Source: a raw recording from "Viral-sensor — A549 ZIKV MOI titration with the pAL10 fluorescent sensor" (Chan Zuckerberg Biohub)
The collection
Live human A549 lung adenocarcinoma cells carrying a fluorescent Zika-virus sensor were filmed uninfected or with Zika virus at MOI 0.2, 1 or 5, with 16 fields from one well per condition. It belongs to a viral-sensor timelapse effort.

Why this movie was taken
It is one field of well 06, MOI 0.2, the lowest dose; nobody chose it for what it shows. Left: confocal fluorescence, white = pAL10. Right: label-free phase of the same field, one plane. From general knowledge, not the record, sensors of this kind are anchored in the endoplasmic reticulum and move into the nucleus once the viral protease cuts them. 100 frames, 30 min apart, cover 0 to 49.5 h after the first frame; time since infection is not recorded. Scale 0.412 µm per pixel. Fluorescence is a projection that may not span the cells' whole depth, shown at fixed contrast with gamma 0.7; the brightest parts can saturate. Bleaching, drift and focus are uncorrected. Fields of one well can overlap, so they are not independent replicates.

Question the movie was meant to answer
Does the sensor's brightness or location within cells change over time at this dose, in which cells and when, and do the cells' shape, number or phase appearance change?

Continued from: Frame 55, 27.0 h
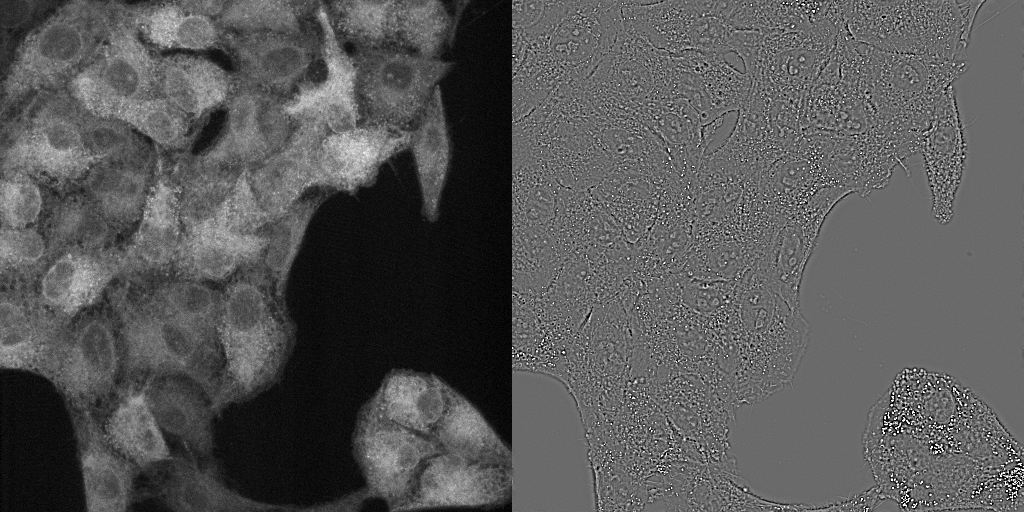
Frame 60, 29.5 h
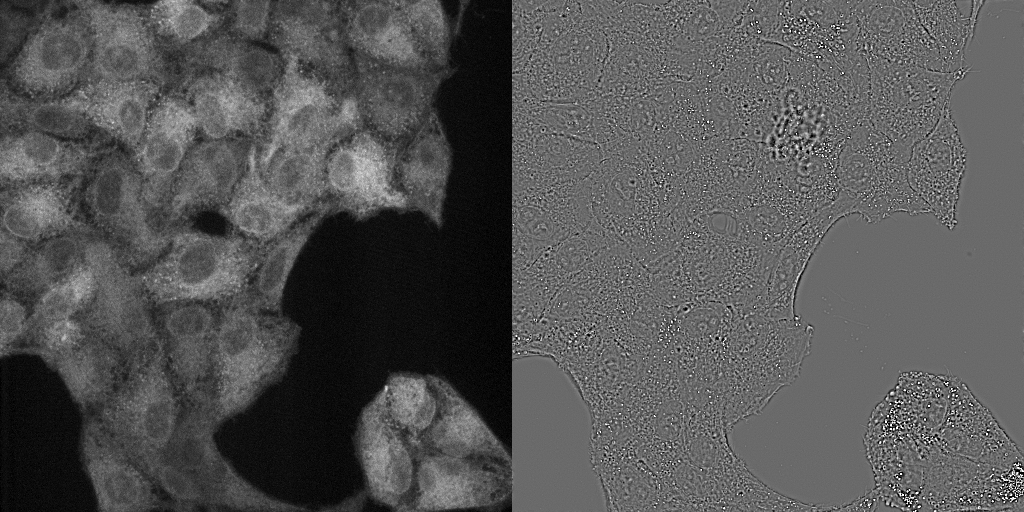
The A549 island is closing its notch by spreading and renewed contact, with no new sensor cleavage. The separate spindle broadens from 29.0 h and by 29.5 h touches the bright margin cell, turning two free edges into one. As that margin cell spreads, its ER gathers on one side and a rimmed nucleus, less bright than that ER, emerges. Several other central nuclei also regain clear, darker outlines, supporting crowding or focus at 27.0 h.

No reporter-filled nucleus reappears where the notch cell was. Its dark remnant is still visible at 27.5 h and loses its round outline by 28.0 h; a dim patch beside the neighbour lasts until 29.0 h and is covered by 29.5 h, as if bordering cells fill the vacated space. A lower-left margin cell rounds at 28.0 h into what look like paired bodies, which flatten by 29.0 h, probably division.

One interior slit closes while another hole opens. The granular cluster that appears over the central cells at 29.0 h, about 25 µm from the lost cell, is probably out-of-focus debris and could include its remains. Cells beneath stay spread, so it does not mean spreading virus-induced death.

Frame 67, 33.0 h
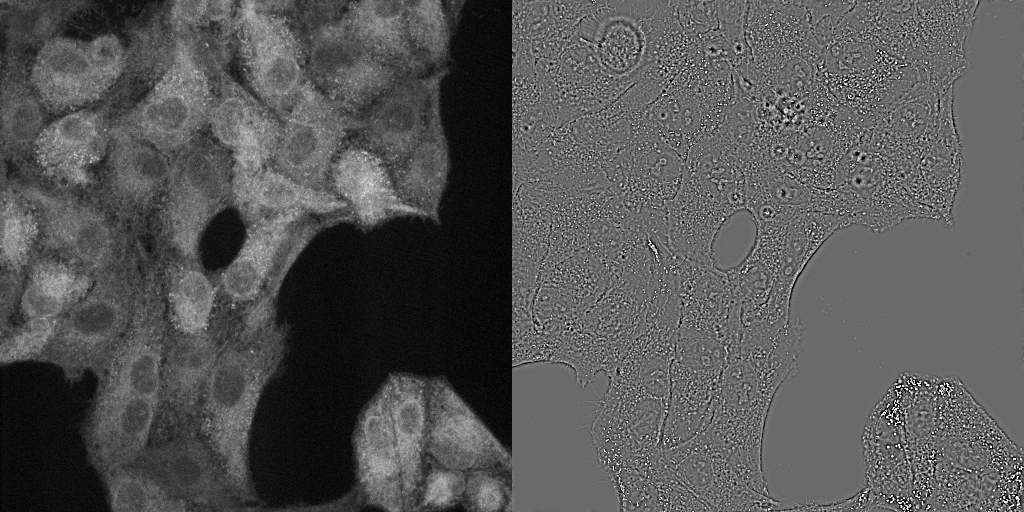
The A549 island is still proliferating, with no new sensor cleavage. The cell below the interior hole keeps a rimmed nucleus at 30.0 h, rounds with a phase halo by 30.5 h and gives way to two smaller cells by 31.0 h. Its rounding turns the hole into a wide gap crossed by fine fibres. As the daughters respread, the gap becomes a smooth oval by 32.0 h, probably under tension in the bordering cells, and both daughters show darker nuclei by 33.0 h. In the detached colony, one cell rounds around a dark core at 31.5 h, and the two small bright cells there from 32.0 h are probably its daughters.

A punctate left-interior cell contracts by 32.5 h; its spots are cytoplasmic, perhaps vesicles or aggregates, so they do not show reporter release. The bright margin cell loses its clear nuclear outline by 32.0 h, but it also compacts, making thicker ER likelier. At upper left, a cell loses its clear nuclear outline by 32.5 h and at 33.0 h is a rounded, haloed body around a small dark core, probably in mitosis, though early death is not excluded.

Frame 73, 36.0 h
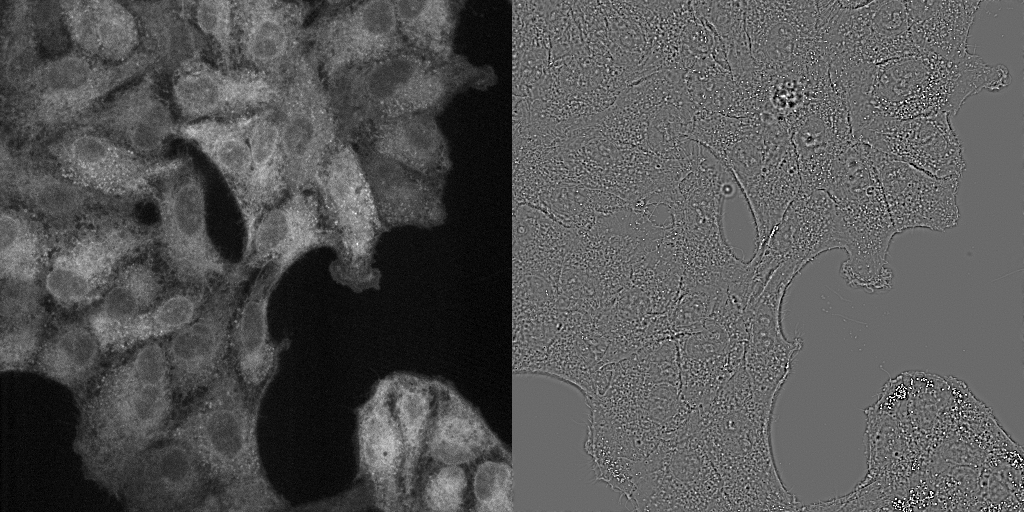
Traction is reshaping the A549 island faster than adhesion can hold it, with no new sensor cleavage. The cell body on the gap's inner side compacts by 34.0 h, brightening its pAL10 and obscuring any nucleus, while the oval gap lengthens into a lens. As it respreads, two adjacent rimmed nuclei emerge by 36.0 h, neither brighter than the surrounding ER, so stacked or overlapping cytoplasm explains the brightening better than reporter release. A smaller gap to the left opens by 34.0 h, then narrows.

The bright margin cell loses its outward attachment and pushes a ruffled lobe into the notch at 34.5 h. The lobe narrows to a point at 35.0 h and spreads again by 36.0 h, probably alternating protrusion and contraction. A right-edge cell extends a similar lobe.

The haloed upper-left body loses its halo by 33.5 h, and two small adjacent cells, each with a nucleus, lie there by 34.5 h. It was therefore most likely a dividing cell, not a floating or dying one. The detached colony's small cells enlarge, as respreading daughters would.

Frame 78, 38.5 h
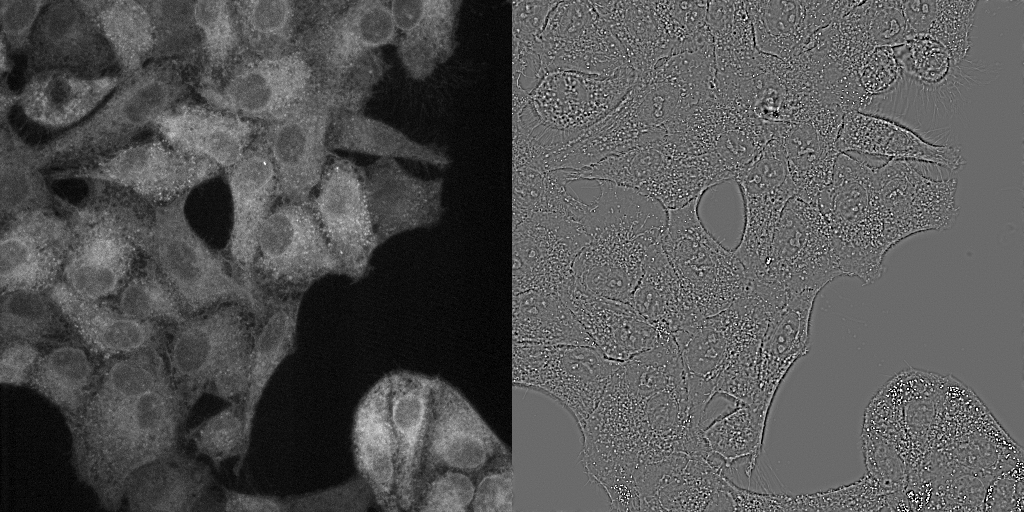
The A549 cells enter another round of division while the island's right edge loosens, with no new sensor cleavage. The large, dim upper-right cell pulls back at 38.0 h, and by 38.5 h two rounded bodies, probably its daughters, sit behind a fan of retraction fibres. A lower-island cell rounds around an irregular dark core at 38.0 h; by 38.5 h a small cell beside a new gap is probably one daughter, but a partner is unclear. At upper left, a cell with an ordinary rimmed nucleus at 38.0 h compacts around a dark core, probably entering mitosis.

Slits open on both sides of a right-edge cell, leaving it a taut spindle, while the central gap shortens as its neighbours spread. The two nuclei beside that gap belong to separate cells, which part by 37.0 h, supporting overlapping cytoplasm.

The punctate bright margin cell has withdrawn its lobe by 37.0 h. Its rimmed nucleus reappears by 38.5 h, no brighter than the surrounding ER, again favouring thicker ER over reporter release.

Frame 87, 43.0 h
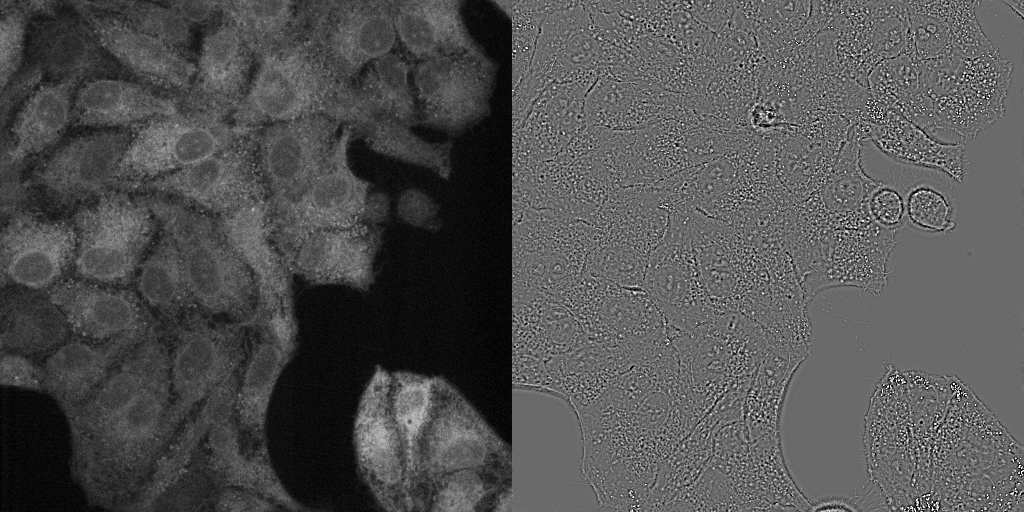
The A549 island completes several divisions and reseals its interior, with no new sensor cleavage. The upper-left cell with a dark core becomes two round daughters by 39.0 h, confirming mitosis; they respread to cover the bare substrate beside them and show rimmed, darker nuclei by 42.0 h. The upper-right pair also flattens, supporting division rather than death. The central gap rounds and shrinks at 39.0 h and is closed by 41.0 h, probably by lamellae spreading inward until new contacts form.

At the right edge, the dim cell below the taut spindle withdraws by 42.0 h, opening a gap. Two haloed, rounded bodies occupy its place at 43.0 h, probably its daughters, although early death is possible until they respread.

In the detached colony, the narrow middle cell's nucleus becomes indistinct at 41.0 h, regains a rim and darker interior at 42.0 h, then blurs again. That reversal, in a narrow, crowded cell, favours overlying ER over sustained reporter entry.

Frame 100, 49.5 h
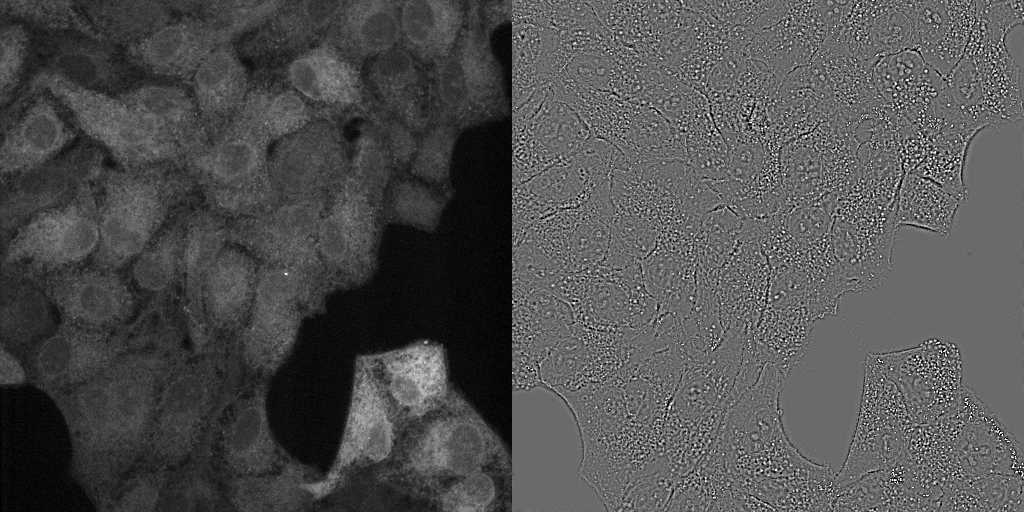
The A549 island is still dividing and resealing at the end of the movie, and no further cell has followed the notch cell in filling its nucleus with reporter. The haloed right-edge bodies flatten by 45.0 h, arguing against death. The taut spindle above them rounds into paired bodies at 46.0 h, and small adherent cells there by 47.5 h are probably its daughters. A broad central cell rounds around a dark, irregular band at 45.0 h, probably chromosomes; two compact cells, probably daughters, refill the bared substrate by 46.0 h. An upper-island cell contracts around another dark core at 47.5 h, opening gaps beside it, and two compact cells lie there by 48.0 h, probably its daughters.

The detached colony's narrow middle cell pushes out a ruffled lobe at 45.0 h and brightens, but its nucleus emerges rimmed and no brighter than surrounding ER by 49.5 h, favouring overlying ER again. Its neighbour draws out a tail toward the island, and dim cells bridge the base of the channel.

Some left-interior nuclei nearly match their cytoplasm but do not clearly exceed it, while overall dimming may be bleaching or focus. Over 49.5 h, this field shows one probable infection, in the notch cell from about 18 to 26 h, and no spreading death. Infections too early or weak to cleave detectable sensor remain possible.

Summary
Zika NS2B-NS3 protease should cut ER-anchored pAL10 and let the reporter enter the nucleus. At 0 h the A549 cells carry ER-patterned sensor around darker, rimmed nuclei. One edge cell, the notch cell, then responds: by 18 h a smooth, nucleus-sized pool forms, by 21 h its cytoplasm is nearly empty except for puncta, and the bright nucleus stays visible, shrunken, to 26 h. It vanishes by 26.5 h, leaving a dark remnant that neighbours cover, so the cell probably died. The rest mainly divide, migrate and remodel adhesions. Dividing cells round around a dark core, probably chromosomes, brighten as their ER thickens, then give way to daughters that flatten within an hour or two. Divisions cluster near 14.5-16 h and 20-22.5 h and continue to about 48 h. Rounding and traction open gaps crossed by retraction fibres, which spreading cells reseal: an interior gap present at 33 h is closed by 41 h. The island advances into its notch, and the detached pair becomes a larger colony.

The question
Yes, in one cell. The notch cell's sensor moves from ER to nucleus at about 17.5-18 h after the first frame, matching cells in two other fields of this well and one at MOI 1; two uninfected fields show no such lasting nuclear pool. Without viral staining, infection is still inferred. No second cell responds by 49.5 h, fewer than the nominal dose predicts, so other infections may be absent, blocked or too weak to detect. Other nuclei that lose their outlines usually regain them, favouring thick or overlying ER. Rounded and compact cells brighten only transiently. Cells become more numerous through division, though migration prevents an exact count. Other shape changes track mitosis and adhesion, without spreading death; wild-type A549 cultures elsewhere also kept their confluency for six days after low-dose Zika infection (PMC7349056).

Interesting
The notch cell lasts only about eight hours after its nucleus fills, whereas a cell in another field of this well keeps a filled nucleus for more than a day. Its small nucleus suggests condensation and death, but extrusion or engulfment by the neighbour could also remove it. I am fairly confident of the response, less of the ending; z-stacks with a membrane dye, a caspase reporter and viral-protein staining would decide.

Refractile granules in island cells thin out toward 36 h and partly recover by 49.5 h, while the detached colony stays more granular throughout, although its granules also decline. One uninfected field dips and recovers too, so focus or crowding is likelier than virus. Neutral-lipid and lysosome dyes in infected and control wells would test it.

Island sensor signal falls by about half over the movie, after allowing for the display's gamma, but by about 30% in the detached colony and in two uninfected fields. Dimming therefore needs no virus. Bleaching is probably shared, with dilution by division, expression differences or cell thickness adding to the island's loss. Lineage tracking with a constitutive reference protein would separate these.

